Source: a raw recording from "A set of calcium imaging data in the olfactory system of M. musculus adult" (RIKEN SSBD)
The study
Two-photon GCaMP imaging in living adult mice at several stages of the olfactory system, comparing activity during nasal airflow (natural breathing, artificial sniffing or continuous flow) and during odors at several dilutions.

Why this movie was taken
It is one of many recordings, in a series pairing ethyl hexanoate/benzaldehyde mixtures with periodic or continuous airflow. Here the label reads 'EHXbz' 1:10000 (proportions unknown) with periodic airflow, inferred as one artificial sniff per 0.6 s. The field is olfactory bulb, mitral/tufted cells (dendrites in glomeruli, inferred); GCaMP variant not recorded. Both panels show the same 509 x 24 µm strip. Top: GCaMP fluorescence in gray, fixed contrast, lightly smoothed. Bottom: dF/F against the mean of 41-46 s, 4 µm blur: black no change, red +30%, yellow +80%, white +150% or more, blue -25%, cyan -50%. 188 frames, 0.106 s apart, each the mean of 3 scans, cover 41.0-60.8 s of a 315 s recording. Stimulus times are not recorded; first onset (of six) near 48 s is inferred from sampled trials of the series. No motion or bleaching correction. The recording was not chosen for its content and may be uneventful.

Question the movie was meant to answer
Does fluorescence in the strip change around the inferred odor time, where and in which direction, and is there any relation to the sniff cycle?

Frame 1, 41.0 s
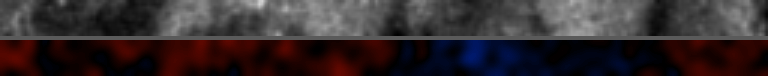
The strip crosses the dorsal olfactory bulb of a living mouse, probably through the glomerular layer. Patches of brighter neuropil roughly 70-150 µm wide, parted by dark gaps, fit one or two glomeruli each, the gaps being periglomerular borders or vessels. In each glomerulus, axons of sensory neurons expressing one odorant receptor release glutamate onto mitral and tufted cell dendrites. Depolarization there admits calcium, which GCaMP reports with a lag of tenths of a second. Periglomerular and short-axon cells inhibit within and between glomeruli, so a mixture can excite some and suppress others. Airflow matters too: in other work, moving air alone locks sensory axons and mitral/tufted cells to the sniff, partly because sensory neurons respond to its mechanical force [PMC7378796]. The experiment asks how an ethyl hexanoate/benzaldehyde mixture acts on this sniff-driven background.

Now, about 7 s before the inferred odor, the dendrites are in their ongoing state. Neuropil on one side and at the far end sits 5-10% above its 41-46 s mean, while one patch between them averages a few percent below, 10% at its lowest points. Neighbouring glomeruli are thus probably at different points of spontaneous or sniff-locked fluctuation, though noise or slight tissue movement could contribute, and one frame cannot reveal a rhythm.

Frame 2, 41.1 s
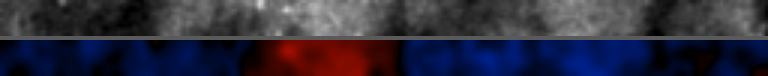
One glomerulus separates from its neighbours: the mitral/tufted dendrites in a patch about 100 µm wide, already about 5% above their mean, climb to about 13% above it, nearer 20% in places. Most of the remaining neuropil, including parts that were raised a tenth of a second ago, slips to 2-10% below. The rise stops at the dark gap bordering the patch, as expected if dendrites sharing one receptor's input gain calcium together. With odor still about 7 s away by inference, the drive is probably an airflow-evoked or spontaneous burst of sensory input.

Lateral inhibition could lower the neighbours, but they may equally be between sniff-driven transients, and their falls are about as large as this rise. Noise or tissue movement may contribute; a uniform brightness change would not raise one glomerulus while the others drop. Whether the rise returns every 0.6 s will test the sniff explanation.

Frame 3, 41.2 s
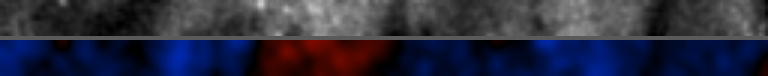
The same glomerulus keeps its raised calcium for a second frame, now easing from about 13% to 9% above its mean across the same 100 µm patch. A rise that persists with the same borders is less likely to be noise. Its slight fade would suit a brief burst of input that has ended, with calcium being cleared and GCaMP slowly releasing it, though a drop of a few percent is too small to read alone.

The other glomeruli stay below their means. The neuropil a few tens of micrometres beyond one edge of the active patch dips further, to about 12% below, while a glomerulus on the other side eases from 8% to 4% below. This uneven shift gives no clear sign of inhibition spreading from the active glomerulus. Because the 41-46 s mean includes any transients in that period, dendrites simply resting between bursts would also read as below it.

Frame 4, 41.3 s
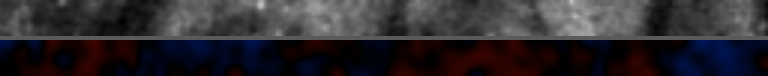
Neighbouring glomeruli now trade places. The one that stood out for two frames loses its excess, its dendrites going from about 9% above their mean to the mean itself in one 0.1 s step. Two of its neighbours rise by as much: a glomerulus across the dark gap from 4% below to 4% above, and the next from 9% below to about its mean. One patch near the far end stays about 5% low.

A fall of this size is within reach of calcium clearance and GCaMP unbinding after a small transient, so it does not argue against a real burst. Glomeruli driven at different phases of the same sniff would alternate like this, but only a return at about 0.6 s intervals would show it. Slight movement through the focal plane from breathing or heartbeat remains possible. The rise in the neighbours could be their own input arriving, so it is not evidence of release from inhibition.

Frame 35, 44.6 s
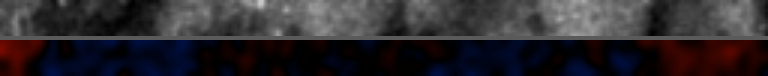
Airflow is pacing the mitral/tufted dendrites well before any odor. Since 41.3 s calcium in almost every glomerulus has risen and fallen about every 0.6 s, with near-end neuropil peaking six times and swinging roughly 10-15% either side of its mean. The interval matches the artificial sniff, so random noise is a poor explanation. Sensory neurons probably fire with each pulse of moving air, as in other work without odor [PMC7378796].

The pulse does not reach every glomerulus at once. The near end and the glomerulus between two dark gaps lead, most others follow within about 0.1 s, and the patch that was high at 41.1 s lags by about 0.2 s. In the latest cycle the glomerulus between the gaps climbed to about 12%, then the two ends peaked at 12-16% a frame later and are now fading. Different receptors' sensitivity to airflow, or local inhibition, could set these lags. The borders hold still, which argues against sideways slippage; movement through focus with each pulse remains possible.

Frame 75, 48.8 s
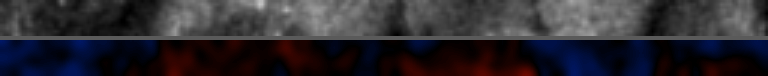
The mitral/tufted dendrites keep following the sniff through about seven more cycles and show no odor response about 0.8 s after the inferred onset. Near-end neuropil reached about 15% above its mean two frames ago and is now 5% below. The adjacent patch peaked about 0.1 s later, at about 10%, and has partly faded. Beyond it, one glomerulus sits within a few percent of its mean while its bright neighbour has slipped slightly below.

The swings match the size, 0.6 s spacing and stagger of the earlier ones, so they are sniff-paced background and not odor-driven excitation or inhibition. Each glomerulus also keeps roughly its own lag from cycle to cycle, as expected if the lag belongs to its receptor's input or local circuit. Movement through focus with each pulse is not excluded. Odor has perhaps not yet reached the epithelium, since onset time is only inferred, or these receptors bind the dilute mixture weakly.

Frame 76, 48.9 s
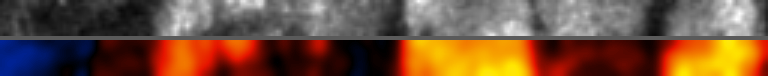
Several glomeruli now become strongly active together, in what looks like the first odor response, about 0.9 s after the inferred onset. In one 0.1 s step, mitral/tufted dendrites in a glomerulus about 90 µm wide go from slightly above their mean to about 65% above it. Those near the far end reach the same level, and a patch nearer the other end reaches 25-40%. All exceed the earlier swings of 10-20%, and the raw GCaMP signal brightens within fixed borders, so noise or movement is a poor explanation.

Odor-laden air has probably reached the epithelium, about when the next sniff-paced rise was due, so the receptors serving these glomeruli fire their axons together. The glomerulus between the two strongest reaches only about 10%, suggesting later drive, weaker receptor binding or local inhibition. The near end dips to about 13% below its mean, only slightly under its usual trough, so new suppression is not shown. Delayed odor arrival now seems likelier than generally weak binding; persistence or 0.6 s repeats remain to be seen.

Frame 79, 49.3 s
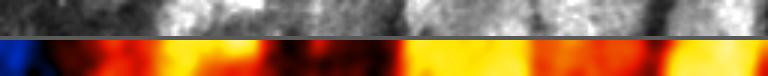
The mixture's excitation builds over about 0.2 s and is now just past its peak. Mitral/tufted dendrites in the wide glomerulus peaked about 95% above their mean and hold 80%; those at the far end peaked near 110% and hold 93%. This rise lasts through consecutive frames, several times larger than the sniff-paced swings, so it strengthens the odor reading. A fast climb and rounded top would suit one volley of sensory input followed by slower calcium clearance and GCaMP unbinding.

The glomerulus between the two strongest joins about 0.1 s later and peaks at 50%, so its weak start was partly a delay. Weakly binding receptors may recruit their axons later, but this glomerulus already trailed the wide one by about 0.05 s in odor-free sniffs. Dim neuropil toward the near end gains about 30%, possibly including scattered light. A stretch between active glomeruli gains under 10%, making the excitation selective.

The near end now misses its sniff-paced rise and stays 12-14% low for four frames, the first sign of odor-linked suppression, whether by inhibition or weaker sensory drive.

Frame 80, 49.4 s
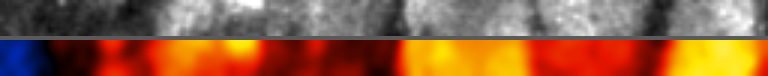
The responding glomeruli now lose calcium together, about half a second after the first rise. Mitral/tufted dendrites in the wide glomerulus fall from about 80% to 66% above their mean, and those at the far end from 93% to 79%. The patch nearer the other end falls from 60-75% to about 50%, and the late joiner from 43% to 30%. A shared, partial decline within unchanged borders fits sensory input that has paused while calcium is cleared and GCaMP unbinds. The weaker responders lose about a quarter to a third in 0.1 s and the strongest about a sixth, so input there may be ending more slowly. Feedback inhibition by periglomerular cells could also help end the burst.

The quiet stretch climbs to about 14%, near the size and timing of its usual sniff-paced rise, which trails the others by about 0.2 s; neither strong recruitment nor release from inhibition is shown. The near end remains about 14% below its mean. If each sniff delivers odor, calcium should climb again within the next few frames.

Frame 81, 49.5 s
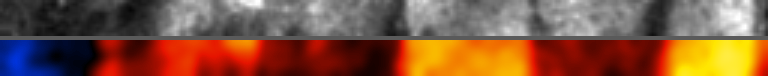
The glomeruli now part ways as the response fades. In the late joiner, mitral/tufted dendrites drop from about 30% to 15% above their mean in 0.1 s, and those in the patch nearer the other end fall from about 50% to 32%. The wide glomerulus eases only from 66% to 59%, while the far-end one stops falling and holds at 79%.

If all expressed the same GCaMP and input simply stopped, they should lose similar fractions. Input probably lasts longer, or returns sooner, where receptors bind the odor well, and the late joiner, starting last and fading first, would suit weak drive cut short by periglomerular inhibition. Halving in 0.1 s is fast for GCaMP, so noise or movement may exaggerate it.

The near end deepens to about 17% below its mean, its sixth low frame in a row. That is a whole sniff without its usual rise, so suppression there is now likelier than ordinary fluctuation. No glomerulus yet climbs again at 49.5 s.

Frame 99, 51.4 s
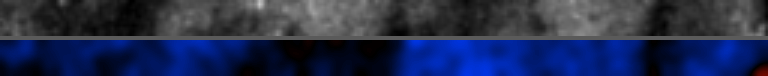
The mixture drives a second wave of excitation, which then ends in an undershoot. From 49.5 s calcium climbs again, to about 95% in the wide glomerulus, 110% at the far end and 50% in the late joiner, matching the first wave about 0.6 s before. The far end and wide glomerulus again lead and the late joiner again trails by about 0.1 s, so its delay repeats. Equal peaks show little adaptation between waves.

No third wave follows. The wide glomerulus returns to its mean by about 50.5 s and sits 17% below it at 51.4 s, under its usual sniff troughs and almost without rhythm for over a second. Far-end neuropil and the late joiner average several percent low. The quiet stretch stays near its mean, which argues against bleaching or a uniform focus shift. Adapted sensory neurons or lasting inhibition probably weaken the sniff-driven drive.

The near end stays 11-20% low until 50.2 s, missing two sniff-paced rises, then resumes its rhythm and reaches 14% at 51.0 s. Its low calcium therefore spans the excitation, as expected for odor-driven suppression.

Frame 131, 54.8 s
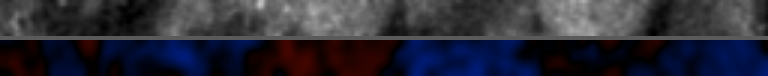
Sniff-paced drive returns slowly to the glomerulus that the mixture excited most broadly. Calcium in the wide glomerulus stays 9-18% below its mean with only faint pulses until about 53.5 s, then swings again every 0.6 s, peaking 3-4% below its mean by 54.1 s. Meanwhile the near end has kept its full rhythm of about 10% either side of its mean, so the airflow itself did not stop. The flattening is therefore local to responding glomeruli.

The far-end glomerulus averages about 8% low, and the responsive patch nearer the other end and the late joiner about 6-7%, while the stretch that barely responded averages slightly above its mean. This split suits a lingering after-effect, probably adapted sensory neurons or slowly fading inhibition. Slow GCaMP decay would leave calcium signal above the mean instead. Uneven focus drift remains possible.

The late joiner touches its mean at 54.8 s only at the crest of a cycle, so its mild low state continues. The near end's latest rise, to about 13%, is its ordinary sniff-paced peak.

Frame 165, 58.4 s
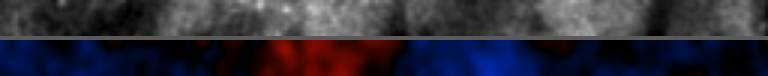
The mitral/tufted dendrites follow the sniff throughout, about 9 s after the odor response began, with no second odor excitation. Calcium rises about every 0.6 s across six cycles. In the latest, near-end neuropil and the responsive patch beside it rise first, to 6-7% above their means, and the stretch that barely responded follows one or two frames later, reaching 10% as the others fall. Its lag of about 0.2 s is the one it had before the odor, which supports airflow reaching glomeruli at fixed phases. Focus movement driven by each pulse could also repeat.

The wide glomerulus now swings with each sniff, but only between about its mean and 10-15% below, averaging 7-9% low. Troughs alone cannot explain this, because its crests have also shifted down, so the after-effect persists though it is fading. The far-end glomerulus and late joiner average 3-5% low. The quiet stretch's pulses have grown slightly larger than before the odor, so its dendrites are plainly active; its receptors probably respond weakly to this mixture.

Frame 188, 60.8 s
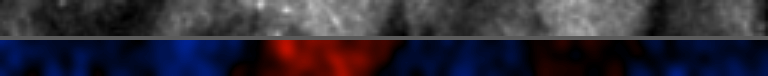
The mitral/tufted dendrites end the recording in sniff-paced fluctuation, with no second odor excitation. Calcium completes about four more 0.6 s cycles since 58.4 s. In the last one near-end neuropil rises first, to about 9% above its mean, the late joiner peaks about 0.1 s later at 11%, and the stretch that barely responded is still climbing, at 13%, as the others fall. The same order cycle after cycle fits airflow-paced input with a fixed lag for each glomerulus, although focus movement driven by each pulse could repeat too.

The wide glomerulus has regained most of its rhythm, about 7% either side of a level still some 6% below its 41-46 s mean, and crests just above that mean once, at 59.4 s. Its sniff-driven drive is thus nearly restored while its resting level lags behind, which suits fading adaptation or inhibition. The near end, with its full rhythm, averages only about 2% low, so general bleaching explains little of this; slow local focus drift remains an alternative.

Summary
Sensory axons expressing one receptor converge on each glomerulus and excite mitral/tufted dendrites, whose calcium GCaMP reports; airflow delivers this input in pulses. Before the odor, calcium in nearly every glomerulus rose and fell about every 0.6 s, by roughly 5-15%, each glomerulus keeping its own lag. The near end and wide glomerulus led, others followed within 0.1 s, and the quiet stretch lagged by about 0.2 s. Companion recordings of the same strip in continuous airflow lack this rhythm, so it comes from the pulsed flow, although focus movement driven by each pulse is not excluded.

At 48.9 s several glomeruli were strongly excited together. The wide glomerulus reached 94% above its mean and the far end 108%; the late joiner reached 50% about 0.1 s later, and one stretch gained under 10% on average. Calcium dipped near 49.5 s and climbed to the same heights at 49.6-49.8 s. The near end meanwhile sat about 15% below its mean and missed two sniff-paced rises. After about 50.5 s the wide glomerulus fell 12-18% below its mean, lost its rhythm until about 53 s, and was still about 6% low at the end.

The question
Yes. Fluorescence rises in the wide glomerulus, the far end and a patch nearer the other end, more weakly in the late joiner, and falls over some 30 µm at the near end from 48.9 to 50.2 s. Afterwards the responders sit below their means.

The sniff relation before and after the odor is clear: the 0.6 s period dominates throughout the strip. The odor response began about when the next sniff-paced rise was due. Its two peaks are about 0.6 s apart, but companions in continuous flow also show two such peaks, so the odor itself was probably pulsed and the peaks cannot be credited to sniffing alone. With this mixture the dip between them is deeper in periodic flow in several glomeruli. Without airflow and odor-valve records, absolute phase and latency are unknown, and one trial cannot separate the two odorants.

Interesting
1. The wide glomerulus undershoots by 12-18% and loses its rhythm for over 2 s while the near end keeps pulsing. A companion in periodic flow shows the same, whereas in continuous flow the undershoot is only 3-4% after peaks at least as large. The excited glomerulus has probably lost sniff-driven drive, through adapted sensory neurons or lasting inhibition; in other work the bulb itself adds adaptation [PMC8474650]. I am fairly sure of the effect, less of its cause. Imaging sensory axon calcium, or blocking GABA receptors locally, would help separate these.

2. The near end is suppressed during the odor. Lateral inhibition or reduced sensory firing could cause this, and odor-evoked suppression of mitral/tufted cells is known [PMC6597857]. The companion with the same mixture in continuous flow dips about 8%, which supports it, but the two with the other mixture label dip 5% or less. Confidence is moderate, because this region lies at the field's edge. Repeats with each odorant alone and imaging of sensory axons would test it.

3. The late joiner trails the wide glomerulus by about 0.1 s on both odor waves, and by about 0.05 s in odor-free sniffs. Part of its delay therefore probably belongs to the glomerulus, not only to weak binding of this odor. Confidence is low at 0.1 s resolution. Faster imaging across concentrations should show whether stronger drive shortens the delay.

